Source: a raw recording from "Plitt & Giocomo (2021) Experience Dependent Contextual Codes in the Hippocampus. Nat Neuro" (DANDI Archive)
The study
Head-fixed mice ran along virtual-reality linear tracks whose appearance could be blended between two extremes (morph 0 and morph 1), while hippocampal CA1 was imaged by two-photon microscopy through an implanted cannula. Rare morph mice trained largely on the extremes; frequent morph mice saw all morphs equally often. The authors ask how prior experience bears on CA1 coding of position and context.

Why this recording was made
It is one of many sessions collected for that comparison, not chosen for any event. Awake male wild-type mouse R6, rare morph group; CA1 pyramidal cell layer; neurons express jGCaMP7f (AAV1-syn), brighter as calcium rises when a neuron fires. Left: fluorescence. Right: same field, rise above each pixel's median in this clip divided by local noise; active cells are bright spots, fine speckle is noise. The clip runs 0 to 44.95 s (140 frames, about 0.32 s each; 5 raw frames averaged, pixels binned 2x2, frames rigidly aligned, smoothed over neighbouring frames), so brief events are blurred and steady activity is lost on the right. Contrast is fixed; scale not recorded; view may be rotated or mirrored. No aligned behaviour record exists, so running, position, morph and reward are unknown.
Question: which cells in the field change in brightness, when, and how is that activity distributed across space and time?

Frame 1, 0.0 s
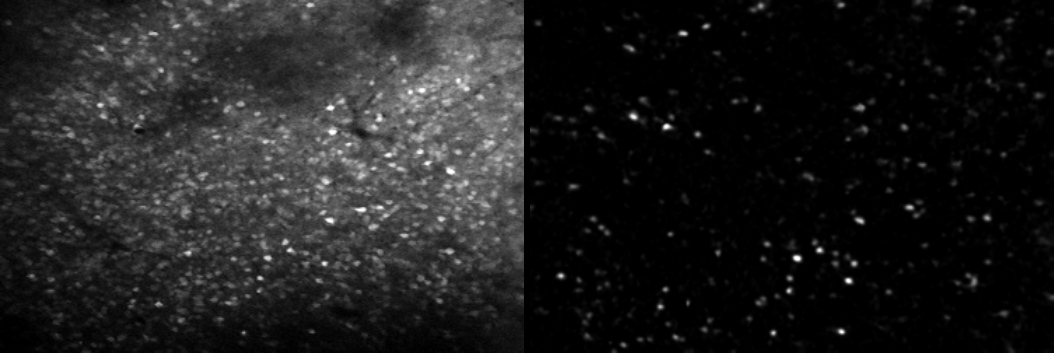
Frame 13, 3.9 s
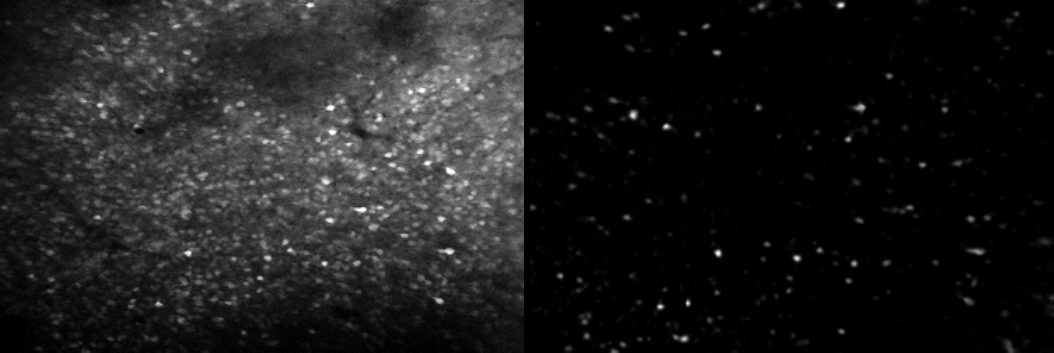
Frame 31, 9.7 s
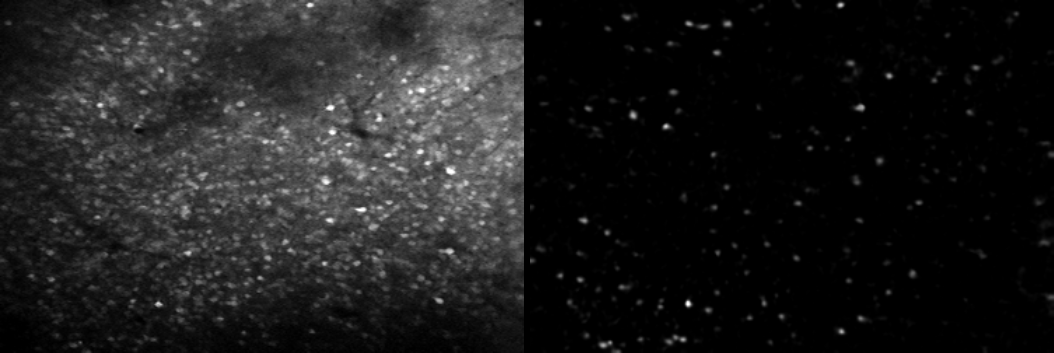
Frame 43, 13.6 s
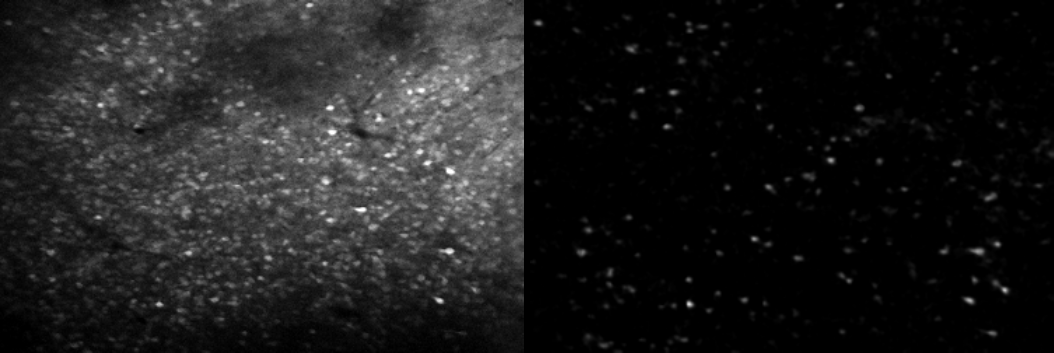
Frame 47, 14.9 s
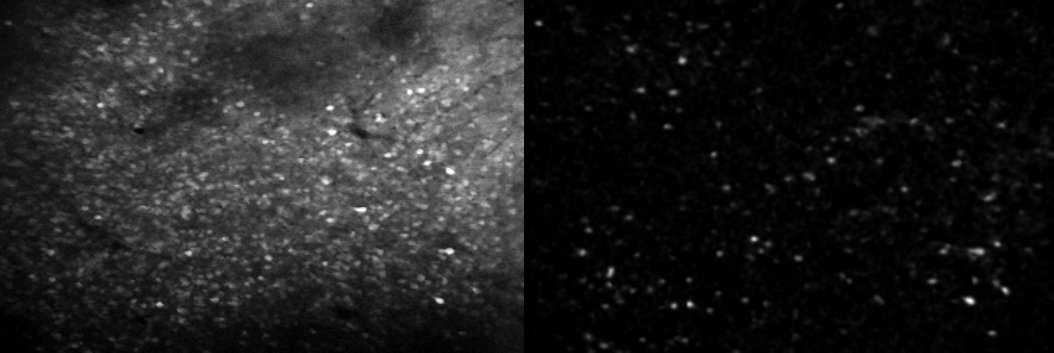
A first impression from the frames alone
The repeat is one-sided: the activity before 13 s does not come back before 39 s. Seen: the 13–18 s sequence returns 26–28 s later, but at the same lag the earlier part does not. The strong lower-middle group at 0 s is not matched by the cells leading at 27–29 s, and the sparse maps of 5–12 s differ from those of 32–38 s. The notes likewise found only one recurrence. If a lap takes about 26 s and begins near 13 and 39 s, the end of one lap would have to differ from the end of the next while the two starts look alike. Inference: the laps may have had different morphs or running speeds, the start of the track may be coded more consistently, or the mouse may have been stationary or between trials early on. This constrains the simple two-lap explanation and bears on the study's context question.

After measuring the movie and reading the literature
Unmatched early activity probably reflects a late-lap pause
The brain-cell pattern of the first 11 seconds does not come back during the following run, probably because the mouse was paused late on the track near the reward while later it was running along it, although no running record exists to confirm this.

What cannot be tested comes first: this recording has no wheel, lick or morph record, so a stop is inferred. The control for decoding stops was mixed: 567 decoded from 570 gave the right phase in 25 of 25 gap and 55 of 79 running frames, but 8 of 20 stop frames by activity and 15 of 20 by onsets.

The first reader's observation holds. Activity at 0-12 s does not return at 27-39 s: best correlation 0.05 against a shuffle limit of 0.14, and time warping finds nothing, while the same test finds the 12-18 versus 38-45 s repeat. The break is nearer 11 s than 13 s.

Movie 570 shows the same field in the same mouse with behaviour attached. Against it, 33 of 33 early frames match above chance by activity: 24 to leaving the reward area, 9 to the post-reward stop, none to running or to the gap. After 11 s, 101 of 106 frames match by onsets and read out mostly in order: leaving, gap, a lap start near 17 s, the track until about 37 s, leaving, gap. So 0-11 s and 27-37 s are not the same stretch of two laps. One is late-lap, probably paused; the other is running. The repeated segment is lap exit plus the gap, and there the two laps agree (onset r 0.35-0.67). That removes the ground for saying that track starts are coded more consistently than ends.

Evidence against the stop is real. By onsets just 3 of 33 early frames exceed threshold; the early block ranks at 4% (activity) and 18% (onsets) among time-shifted blocks; cells newly active at 4-10 s prefer no phase (15/13/15/17); one running epoch matches pooled onsets at 0.14, near the 0.20-0.23 of stops. Only 30 of the 60 strongest early cells are raised in 570's stop or leaving phase, though 1 of 60 is raised in its lap 18 run. I put late-lap reward region at 0.85 and an actual stop at 0.7.

Could processing have made it? The analysis used the left panel, so the right panel's median subtraction is not involved. Frame averaging and 1-2-1 smoothing blur events by under a second and cannot create an 11 s mismatch. Within-clip normalisation exaggerates negative correlations, and slow calcium decay lengthens the early block and may carry much of its cross-session match. Excerpting matters most: the clip starts in mid-lap, so only a lap's tail is available for comparison.

Nearest opened paper: PMC13400744, place coding during immobility. Nothing new in kind remains. The source paper could not be opened. The mismatch, in this one mouse and clip, does not by itself bear on morph or context.

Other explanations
1) Different morphs on the two laps. Untested (morph unknown) and not needed: the early stretch and 27-37 s decode to different phases, and where lap exit overlaps the two match (onset r 0.35-0.67 at 11.3-13.9 s). In 570 different-morph mid-laps also fail to match, so morph could add to a mismatch. As main cause, about 0.07.
2) Track start coded more consistently than its end. Not supported: the repeat decodes as lap exit plus between-lap gap, before the next lap start at about 17 s. About 0.03.
3) Blank or between-lap interval during 0-11 s. By activity 0 of 33 frames decode to gap from 570 and 5 of 33 from 567; but in the control 12 of 20 567 stop frames were called gap, so the two can be confused. About 0.08.
4) Slow running late on the track rather than a stop: same place, different speed. Not excluded; the control confuses slow running with stopping. About 0.15, inside the late-lap reading.
5) Decay of cells active before the clip. Contributes, and may carry most of the activity match; it would still mean that the preceding activity was late-lap. 
6) Pure artefact, about 0.03 (see full report).

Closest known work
Nearest: PMC13400744 (passages opened): head-fixed mouse CA1 still encodes location during awake immobility; a running model decodes place in active but not quiet immobility. Same: location-related CA1 activity at rest, different from running. Differs: silicon probes, imposed stops, no morphs.
PMC12229899 (passages opened): VR and two-photon CA1; highest density of reward-relative fields just after reward start, sequences extending sparsely into the teleport. Same: reward-region and between-lap activity. Differs: moved rewards, low speeds excluded from fields.
PMC13107481 (passages opened): CA1 often represents rewarded positions in immobility because mice stop there. Differs: electrophysiology, entorhinal focus.
PMC9065029 (opening in search only, not opened): context representation preserved despite drift.
Left as new: nothing in kind; only the assignment of this unlabelled clip to lap phases using another session.

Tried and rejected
Time warping of 0-12 s against 27-39 s and 19-45 s, forward and reversed: no match. Mirrored or flipped field registration: rejected. Within-clip recurrence alone for lap timing: insufficient, replaced by cross-session templates. 567 as template: offset field, 520 ROIs, weaker, used as support only. Global brightness has no step explaining 11 s. Newly active cells at 4-10 s as independent proof of a stop: failed, no phase preference. Decoding stop from leaving by activity: unreliable in the labelled control.

